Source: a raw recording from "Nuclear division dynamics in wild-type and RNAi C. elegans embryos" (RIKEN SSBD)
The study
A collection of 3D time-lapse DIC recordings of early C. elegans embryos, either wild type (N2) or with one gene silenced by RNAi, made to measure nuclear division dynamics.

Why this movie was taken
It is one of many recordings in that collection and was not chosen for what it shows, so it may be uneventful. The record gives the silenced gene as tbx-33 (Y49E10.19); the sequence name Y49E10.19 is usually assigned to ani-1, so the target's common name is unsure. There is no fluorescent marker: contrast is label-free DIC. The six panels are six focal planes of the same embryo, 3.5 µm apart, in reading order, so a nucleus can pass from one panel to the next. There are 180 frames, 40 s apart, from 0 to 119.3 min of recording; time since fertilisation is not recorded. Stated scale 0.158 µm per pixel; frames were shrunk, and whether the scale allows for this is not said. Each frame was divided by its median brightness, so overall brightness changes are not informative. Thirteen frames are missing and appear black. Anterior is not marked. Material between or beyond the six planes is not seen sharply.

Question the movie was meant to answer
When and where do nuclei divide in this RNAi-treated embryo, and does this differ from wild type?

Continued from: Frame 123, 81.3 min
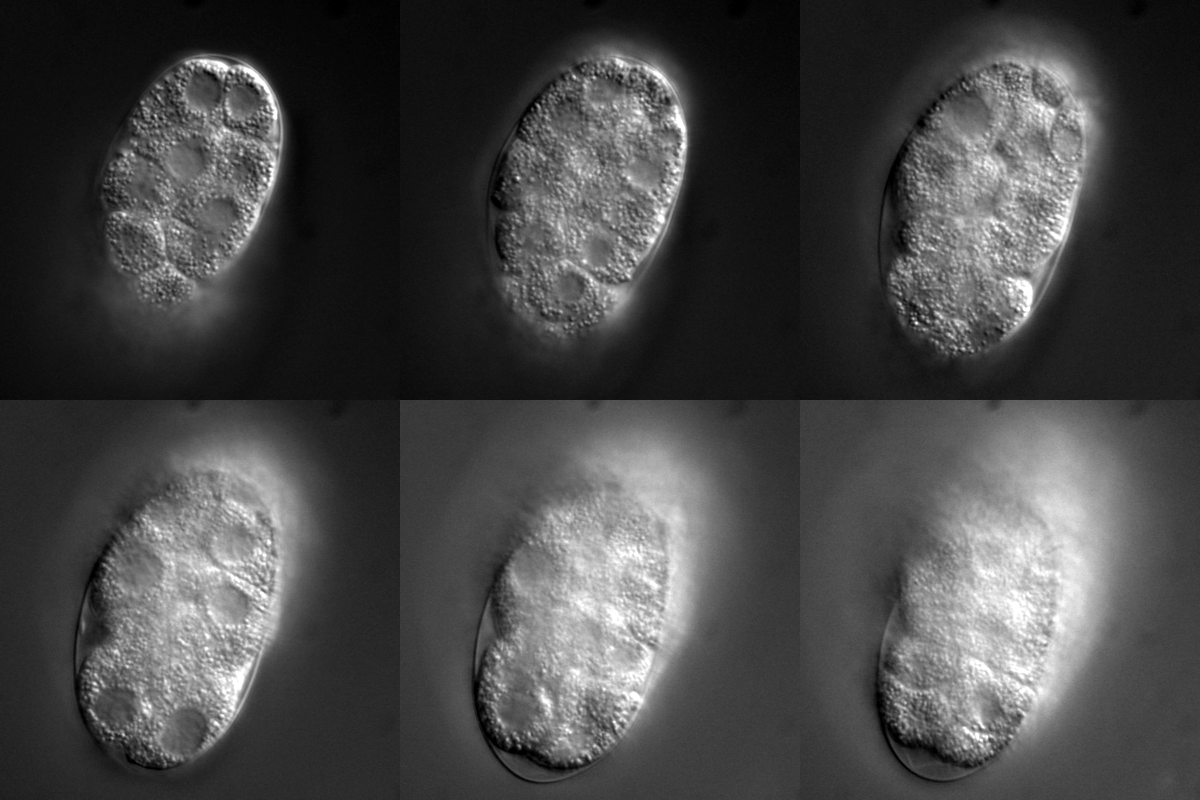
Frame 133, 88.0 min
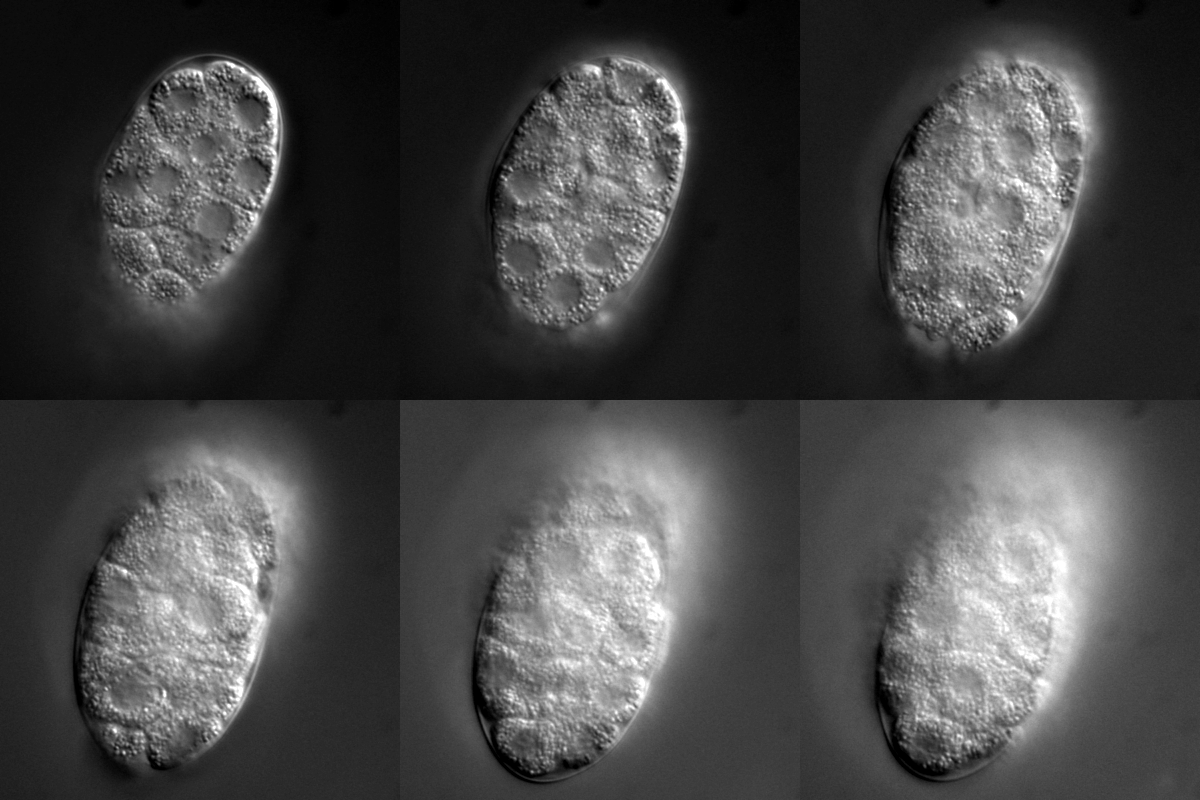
Another group of deeper cells is probably in mitosis, while the shallow daughters from the last wave are back in interphase. At the embryo's deep end, both large round nuclei in the fourth plane are lost between about 83 and 84.6 min. A notch there deepens into a cleft by 84.6–86.0 min, so at least one of these cells has probably divided. They descend from the front ABa daughter, the last AB-derived cell but one to divide before, so their lateness is inherited. A large mid-flank nucleus fades by about 86 min as that flank becomes notched, suggesting envelope breakdown and cortical contraction; sinking remains possible. At the shallow end two nuclei that probably belong to C's daughters also fade at 85–86 min, about 26 min after C divided.

The deep flank that had withdrawn refills the shell, and a partition crosses it by 82.6 min, fitting the mitosis suspected there. The two E-daughter nuclei stay intact and drift from the flank toward the middle, as ingressing gut precursors would.

The shallow nuclei enlarge, consistent with import and DNA replication. These staggered cycles fit lineages with different clocks. No furrow visibly regresses; small blebs at the deep end do not establish anillin loss.

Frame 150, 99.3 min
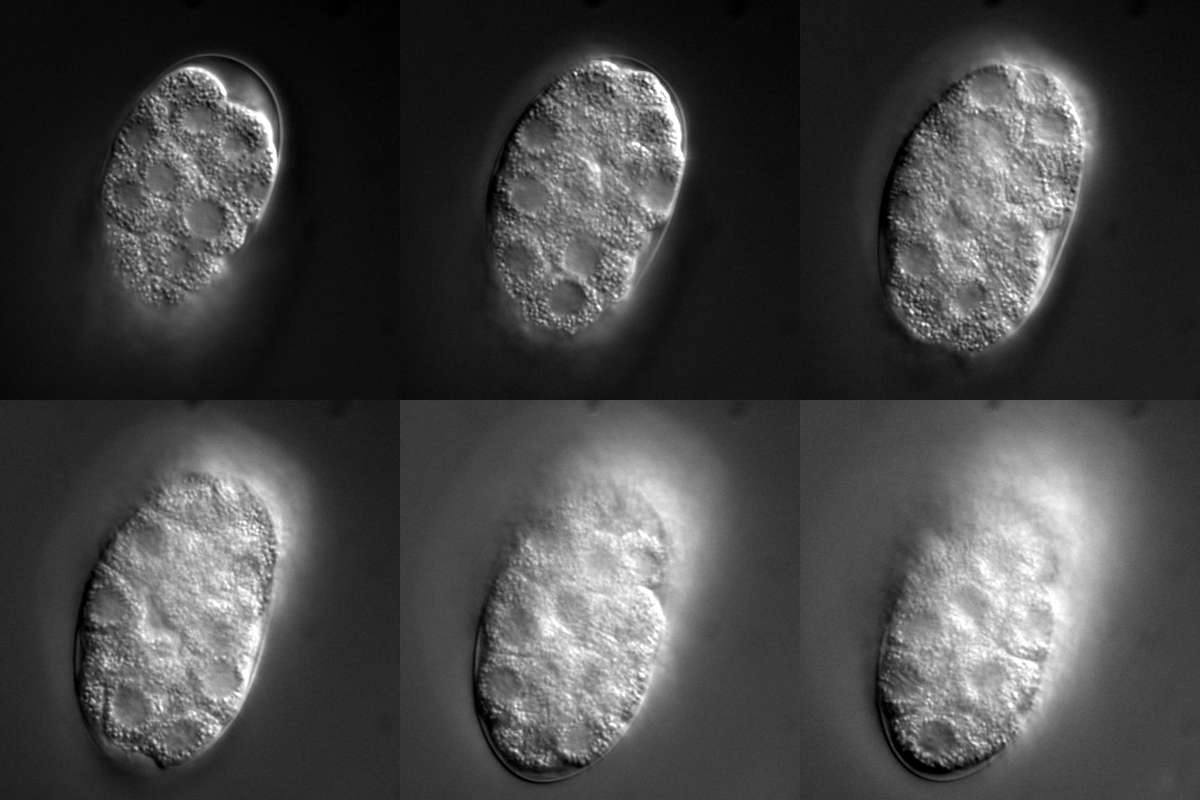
The embryo is mostly in interphase after the last deep divisions, while its cells rebuild nuclei and rearrange. Toward the deep end, separate small nuclei become distinct by 95–97 min in the third plane, with more in the deeper planes by 99.3 min. These are probably re-formed daughter nuclei, which strengthens the division inferred around 84.6–86.0 min, although cells shifting between planes may contribute. The earlier surface bleb has gone by 90.0 min, suggesting transient cortical contraction rather than failed cytokinesis.

The large mid-embryo nucleus that stays sharp until 95.3 min belongs to an E daughter. It and its sister's nucleus have moved about 5–7 µm inward from the flank since 73 min, and both disappear between about 96 and 98.5 min, probably entering mitosis together. That is about 39–40 min after E cleaved, close to the 40–42 min cycle known for wild-type Ea and Ep (PMC4152275). The long shared cycle and inward path make gut-precursor ingression likely, so endoderm timing looks normal here.

At the shallow end, a cleft between two nucleated cells appears by 92.0 min and widens, and their surfaces withdraw from the shell. Cortical tension or the inward movement of neighbouring cells could explain this.

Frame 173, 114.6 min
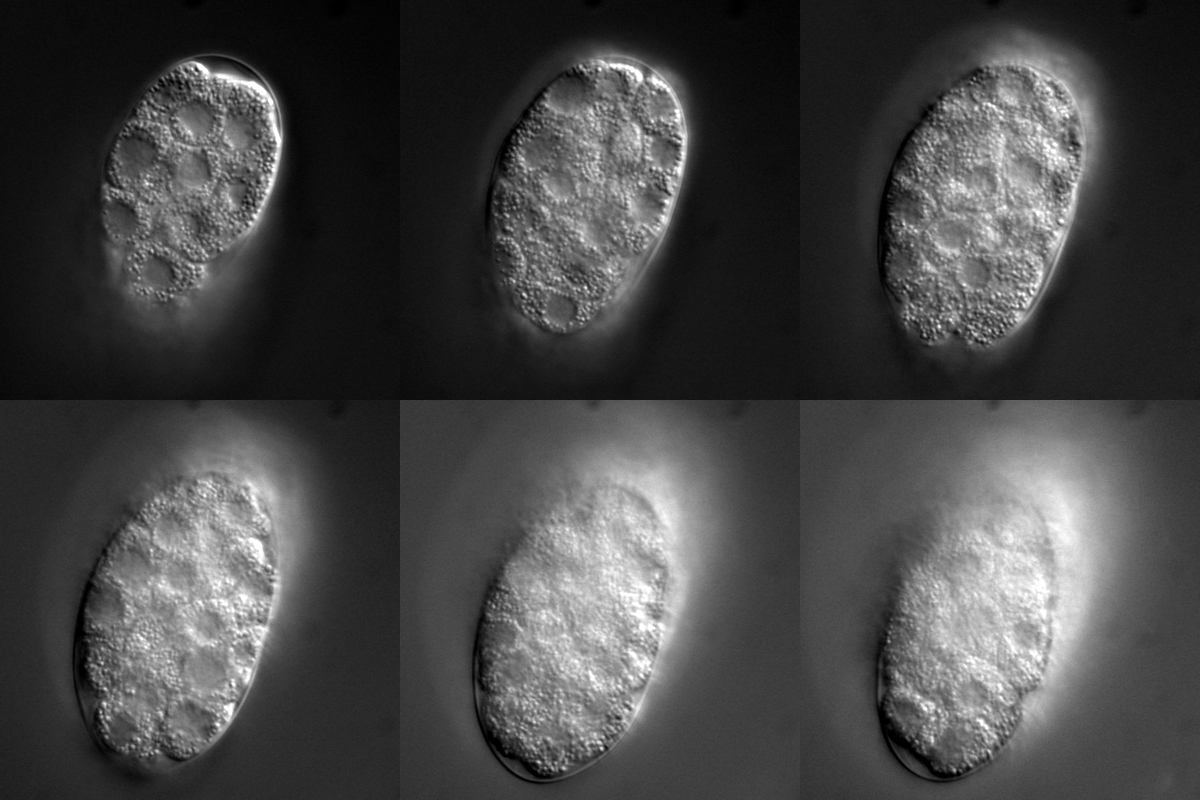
The embryo has entered another round of divisions, beginning toward the deep end and in the adjoining shallow cells. In the second plane, the tip nucleus and its inner neighbour are still recognisable at 102.0 min but lose their outlines by 104.6 min, indicating envelope breakdown. Clefts set off a rounded tip cell by 106.6 min, and a distinct nucleus occupies the tip at 114.6 min, so at least one division there is probably complete.

A flank nucleus beside them stays sharp until 106.6 min, then gives way to an elongated granule-poor zone by 112.0 min, probably a later spindle. By 114.6 min the shallowest plane holds more nuclei, though movement between planes may add some.

If these cells come from the 78–81 min wave, their cycle lasted about 25 min, fitting the gradual slowing of wild-type AB cycles.

The shallow-end cleft largely closes by 104.6 min, and the flank notch fills by 112.0 min. Cell spreading and adhesion probably seal them; gastrulation closure remains unproven. No furrow visibly regresses.

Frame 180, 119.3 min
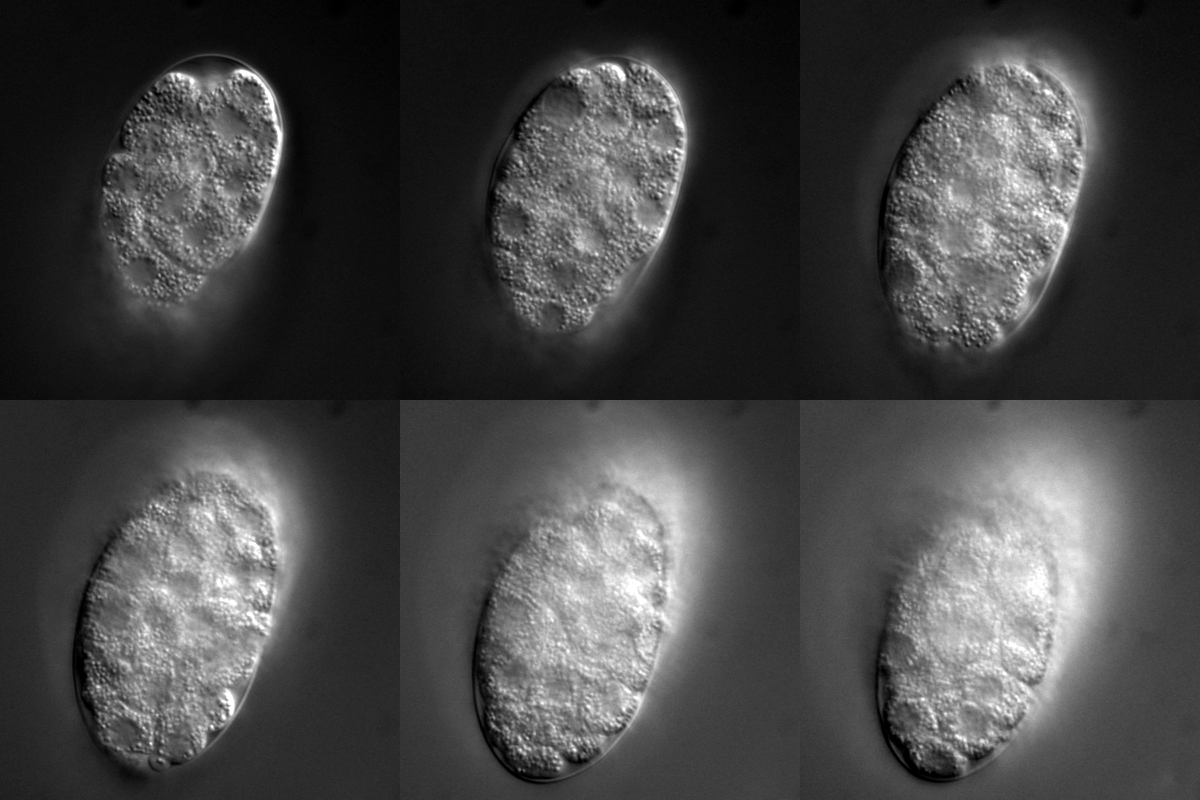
The shallow cells are now entering another mitosis, so the wave that began near the deep end has spread to them. At 114.6–115.3 min the shallowest plane holds several round, sharp nuclei. By 117.3–118.0 min the central ones have lost their outlines, and at 119.3 min granular cytoplasm with vague smooth areas replaces them. This points to envelope breakdown, with spindles probably forming, although no partition is visible yet. Nuclei near the shallow end and at the tip remain recognisable, so the embryo is not dividing as one.

At the shallow end, the notch deepens from 116.0 min between two rounded lobes, at least one still nucleated, so cortical tension is likelier than a furrow. At the deep end, one of the paired cells becomes lobed and its nucleus fades by 119.3 min, probably entering mitosis; the small round body in the nearby cleft could be a bleb or polar body.

Recording ends with cells still cycling and no demonstrated cytokinesis failure. The early slowing of the AB cells has therefore altered the order of divisions without stopping any lineage that can be followed.

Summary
This embryo divides by cycles in which nuclei grow, lose their envelopes and give way to spindles, after which a contractile furrow separates the daughters. P0 entered anaphase at about 2.7 min and finished cleaving by 6.0 min. AB furrowed from 18.0 min and P1 from 20.0 min, giving a diamond-shaped four-cell embryo at 21.3 min. EMS then divided at about 35–36 min, before ABa and ABp at about 37–38 min, and P2 followed by 40.0 min, making eight cells. MS led the next wave at 52–54 min, followed by E and the AB cells at 55–59 min and C at about 59–60 min, leaving about 15 cells with P3 undivided. Later AB waves came at about 77–80, 83–86 (deeper cells) and 102–119 min. E's two daughters sank and moved inward, and both lost their nuclei at about 96–98 min.

At four cells the flank cell beside P2 is EMS and its opposite is ABp. The large cells near the deep end at 76 min are AB descendants, not C and P3, so the suspected delay in C is withdrawn.

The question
The movie shows when early nuclei divide, and their order differs from wild type. In two wild-type embryos of this collection ABa and ABp cleaved 13–15 min after AB's furrow, about 4–5 min before EMS. Here they took about 20 min and fell about 2 min behind EMS, and MS later led the AB cells by about 3 min, whereas in one wild-type embryo it trailed them by about 8 min. EMS, P2 and E's daughters kept roughly wild-type intervals, so AB's daughters were slow rather than EMS fast. AB's lead over P1 at the two-cell stage and the cell arrangement were wild-type-like.

This cannot be credited to the silenced gene: a second embryo with the same gene silenced kept the wild-type order, with AB's daughters ahead of EMS. No gross division failure is demonstrated. Successful furrows do not exclude anillin depletion, because the reported effect in zygotes is loss of one-sided furrowing (PMC12013513). Temperature and knockdown strength are unknown.

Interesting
1. AB's daughters alone lost about 5 min at the four-cell stage, and the changed order persisted. Individual variation, local damage or a weak effect on the AB clock could cause this (confident in the order, low confidence on cause). Histone-GFP lineage tracing of many knockdown and control embryos, with a cell-cycle regulator such as PLK-1 or CDC-25 imaged, would separate them.

2. The P2–EMS partition disappeared at 34.7–36.0 min and returned by 38.0 min. A wild-type embryo shows the same gap at this stage, so a tilted membrane is much likelier than a regressed furrow (moderate to high confidence). A membrane marker with finer z-sampling would settle it.

3. E's daughters moved up to about 7 µm deeper and 5–7 µm inward between about 63 and 95 min, and lasted about 39–40 min, close to the 40–42 min of wild-type Ea and Ep (PMC4152275). This is probably gut-precursor ingression (moderate confidence). The cleft at the shallow end at 92–99 min, largely sealed by 104.6 min, may be related or may be mitotic rounding. Imaging myosin, membrane and an END-1 or END-3 reporter would tell.

